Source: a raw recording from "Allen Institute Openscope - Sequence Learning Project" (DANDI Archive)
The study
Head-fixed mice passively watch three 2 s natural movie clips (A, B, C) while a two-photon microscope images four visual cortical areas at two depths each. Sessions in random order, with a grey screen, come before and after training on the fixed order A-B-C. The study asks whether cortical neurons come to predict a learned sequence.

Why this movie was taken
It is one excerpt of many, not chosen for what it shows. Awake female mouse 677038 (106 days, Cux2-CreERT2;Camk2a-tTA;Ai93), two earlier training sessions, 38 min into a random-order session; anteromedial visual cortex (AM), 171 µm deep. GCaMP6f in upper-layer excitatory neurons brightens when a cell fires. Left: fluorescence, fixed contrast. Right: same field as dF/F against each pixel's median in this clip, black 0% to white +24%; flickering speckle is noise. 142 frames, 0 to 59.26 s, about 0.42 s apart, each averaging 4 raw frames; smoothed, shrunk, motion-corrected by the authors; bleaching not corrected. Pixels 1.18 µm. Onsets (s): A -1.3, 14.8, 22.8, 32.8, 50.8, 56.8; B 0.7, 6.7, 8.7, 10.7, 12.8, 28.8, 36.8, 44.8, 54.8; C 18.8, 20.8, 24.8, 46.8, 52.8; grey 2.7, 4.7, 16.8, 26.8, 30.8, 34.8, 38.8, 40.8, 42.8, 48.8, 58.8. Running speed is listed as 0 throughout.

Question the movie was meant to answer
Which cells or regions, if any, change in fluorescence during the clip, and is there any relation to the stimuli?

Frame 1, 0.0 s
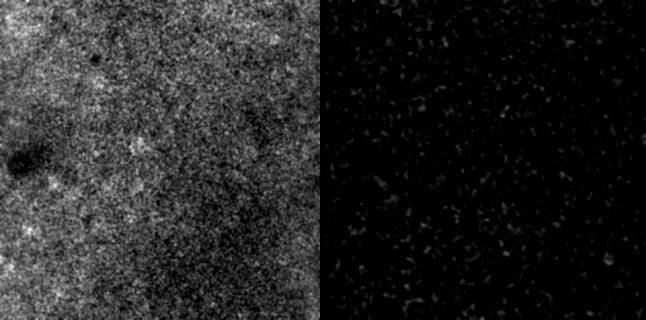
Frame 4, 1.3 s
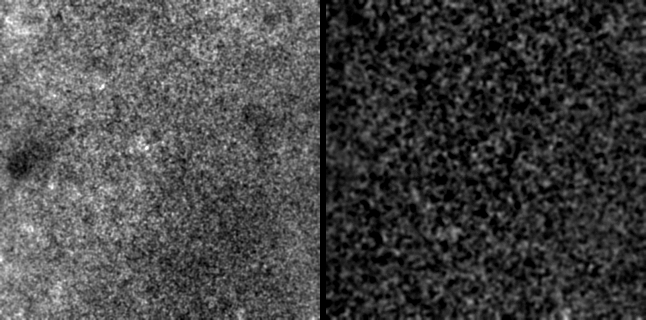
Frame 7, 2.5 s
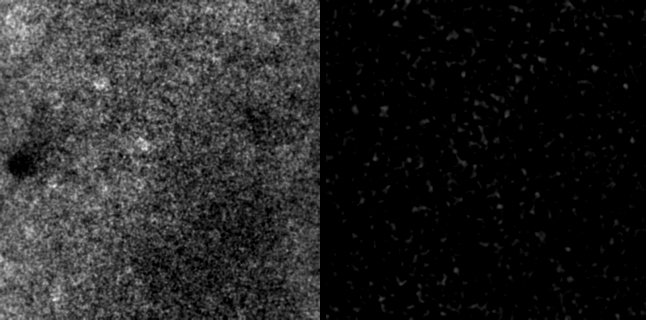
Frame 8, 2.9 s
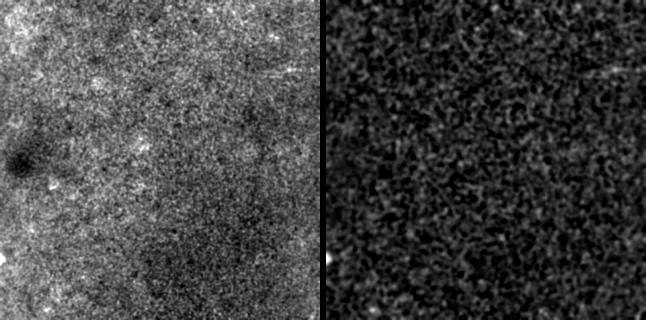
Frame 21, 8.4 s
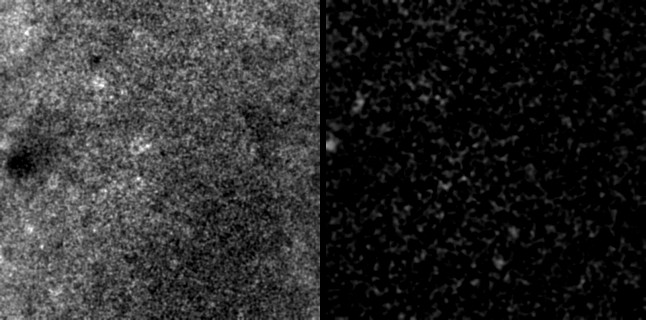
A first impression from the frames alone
A clip-locked dF/F rise that is probably stray stimulus light, not cortical activity. Seen: the field rises about 0.5-0.6 s into clip B and collapses about 1.5-1.9 s into it, over repeated Bs (raised at 1.3, 9.2, 11.3, 13.4 and 55.5 s; low at 2.5, 10.5, 12.6 and 14.7 s). A and late C are low and grey is often intermediate. Bright and dim tissue change by similar absolute amounts and the gap follows. Inference: light is added to the detector as the clip's brightness changes. Neuropil calcium should scale with indicator instead. It matters because a field-wide dF/F average, or cell traces without offset correction, would look like a reliable response selective for B, in a study looking for exactly such differences.

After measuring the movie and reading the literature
Screen light probably leaks into the brain-imaging detector
The whole picture brightens every time movie clip B plays, by the same amount in dark gaps and bright tissue and with the same time course on three different days, so it is very probably display light reaching the microscope's detector rather than brain activity.

Three tests that would settle the source could not be run: a laser-off recording, the clips' luminance, and the simultaneously imaged planes. What follows shows that light is added in time with the clips; that it comes from the screen is inferred.

In this excerpt, the field is brighter early in clip B than late in 9 of 9 presentations, with the mean rising from 939 to 975 raw units and falling to 933. Late A and C drop below the grey-screen level, so the signal follows all three clips rather than B alone.

A calcium response should be larger where there is more indicator. Here the step does not grow with fluorescence: the slope is -0.014, with an interval of -0.039 to 0.006, where a scaling response predicts 0.313. The same mouse's two other sessions give 0.001 and -0.020, against predictions of 0.230 and 0.168. One result is not perfectly flat: in rec_16014633 the step falls from 35 to 24 units towards bright tissue. That is unexplained, but opposite to calcium. The vessel core is too clipped to count.

The waveform repeats. B shows it in 7 of 7 and 11 of 11 presentations in the same mouse on other days, and the main-movie template fits both at r=0.89. One of three other mice shows it in 8 of 8 presentations at 12% of the size; in the other two it is not established. The finding therefore stands for one mouse strongly and a second weakly, not for the dataset.

Image noise rises with the step, which argues against a purely electrical shift. It cannot tell stray light from fluorescence, and the noise gain falls short in brighter tissue. Averaging, smoothing and excerpting are blind to the stimuli and could not produce clip-locked steps.

Uncorrected, 82 of 100 cell-sized spots here seem to prefer B. Subtracting the dark-tissue trace leaves none, while 97 are recovered when a local response is injected. Ordinary ring subtraction at 0.7 leaves 6, so a standard pipeline may already remove most of the problem. Uncorrected traces and field-wide averages remain exposed, and the leak's size differs between sessions (gains 1.02 and 0.73 relative to this one), which could look like a change with training.

The record does not mention it and no paper on the dataset was found. The hazard is well known: PMC6448874 shuttered its monitor during scan lines to avoid it. What is left is a measurement of a known artefact in these excerpts, not new biology.

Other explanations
- Neuropil or population calcium response to B (about 2%). For: neuropil can be strongly visually driven (PMC5519560). Against: excluded slope in 3 of 3 sessions of this mouse; same waveform in a second mouse and area.
- Laser power change (<1%): would scale with fluorescence.
- Focus, motion or blood flow (<1%): would be patterned; the step map shows only single active cells.
- Electronic baseline shift (about 2%): additive and flat, but variance rises; a partial contribution is not excluded.
- Out-of-focus fluorescence or plane crosstalk (about 2%): should be patterned by vessels and shadow. The paired plane was not available.
- Another stimulus-locked light, e.g. a sync square or reflection (about 5%): not separated from the screen.
- Processing artefact (<1%): a fixed display contrast, 4-frame averaging, smoothing, motion correction and excerpting act blindly to the clips and cannot create clip-locked steps in 9/9, 7/7 and 11/11 presentations. Averaging blurs the onset to 0.42 s; the contrast floor clips the vessel core; the dF/F panel hides the dips.

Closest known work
Nearest, opened (passages): PMC6448874, mouse visual cortex two-photon imaging with the monitor shuttered during scan lines "to avoid stimulus light leak". Same hazard; it prevents the leak and the passages read show no leak trace.
Also opened in passages: PMC6783264, stimulator light must be kept from photomultipliers; PMC9041195, stimulus light interferes with detection, with line-synchronised LEDs as remedy; PMC7515906, filters against stimulus bleed-through in Drosophila; PMC5519560, real neuropil visual responses, the biological rival; PMC10192216, another OpenScope dataset, no leak mentioned in matched passages. PMC4299654: no match for leak terms.
Left as new: only its size and time course in these excerpts of DANDI 000617.

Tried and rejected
- Vessel core as main evidence: 44% of values clipped; unclipped brightness bins used instead.
- Amplitudes from the dF/F panel: black hides falls below the median.
- Calcium decay against instantaneous light: 0.42 s averaging is too coarse.
- "Nothing survives correction" as proof of no real response: dark-trace subtraction removes any uniform signal by construction. It tests only for local responses.
- First claim that spots would fool standard analysis: narrowed. Subtracting 0.7 of a local ring cuts 82, 56, 15 spots to 6, 5, 0. The spots share one offset and are not independent; slightly different spot averaging gave 84, 62, 20.
- rec_16015402 as a fourth repeat: template p=0.015, gain 0.17 (0.04-0.34), but only 2 of 9 presentations rise in dark tissue; several steps read exactly 0, consistent with its coarse display range.

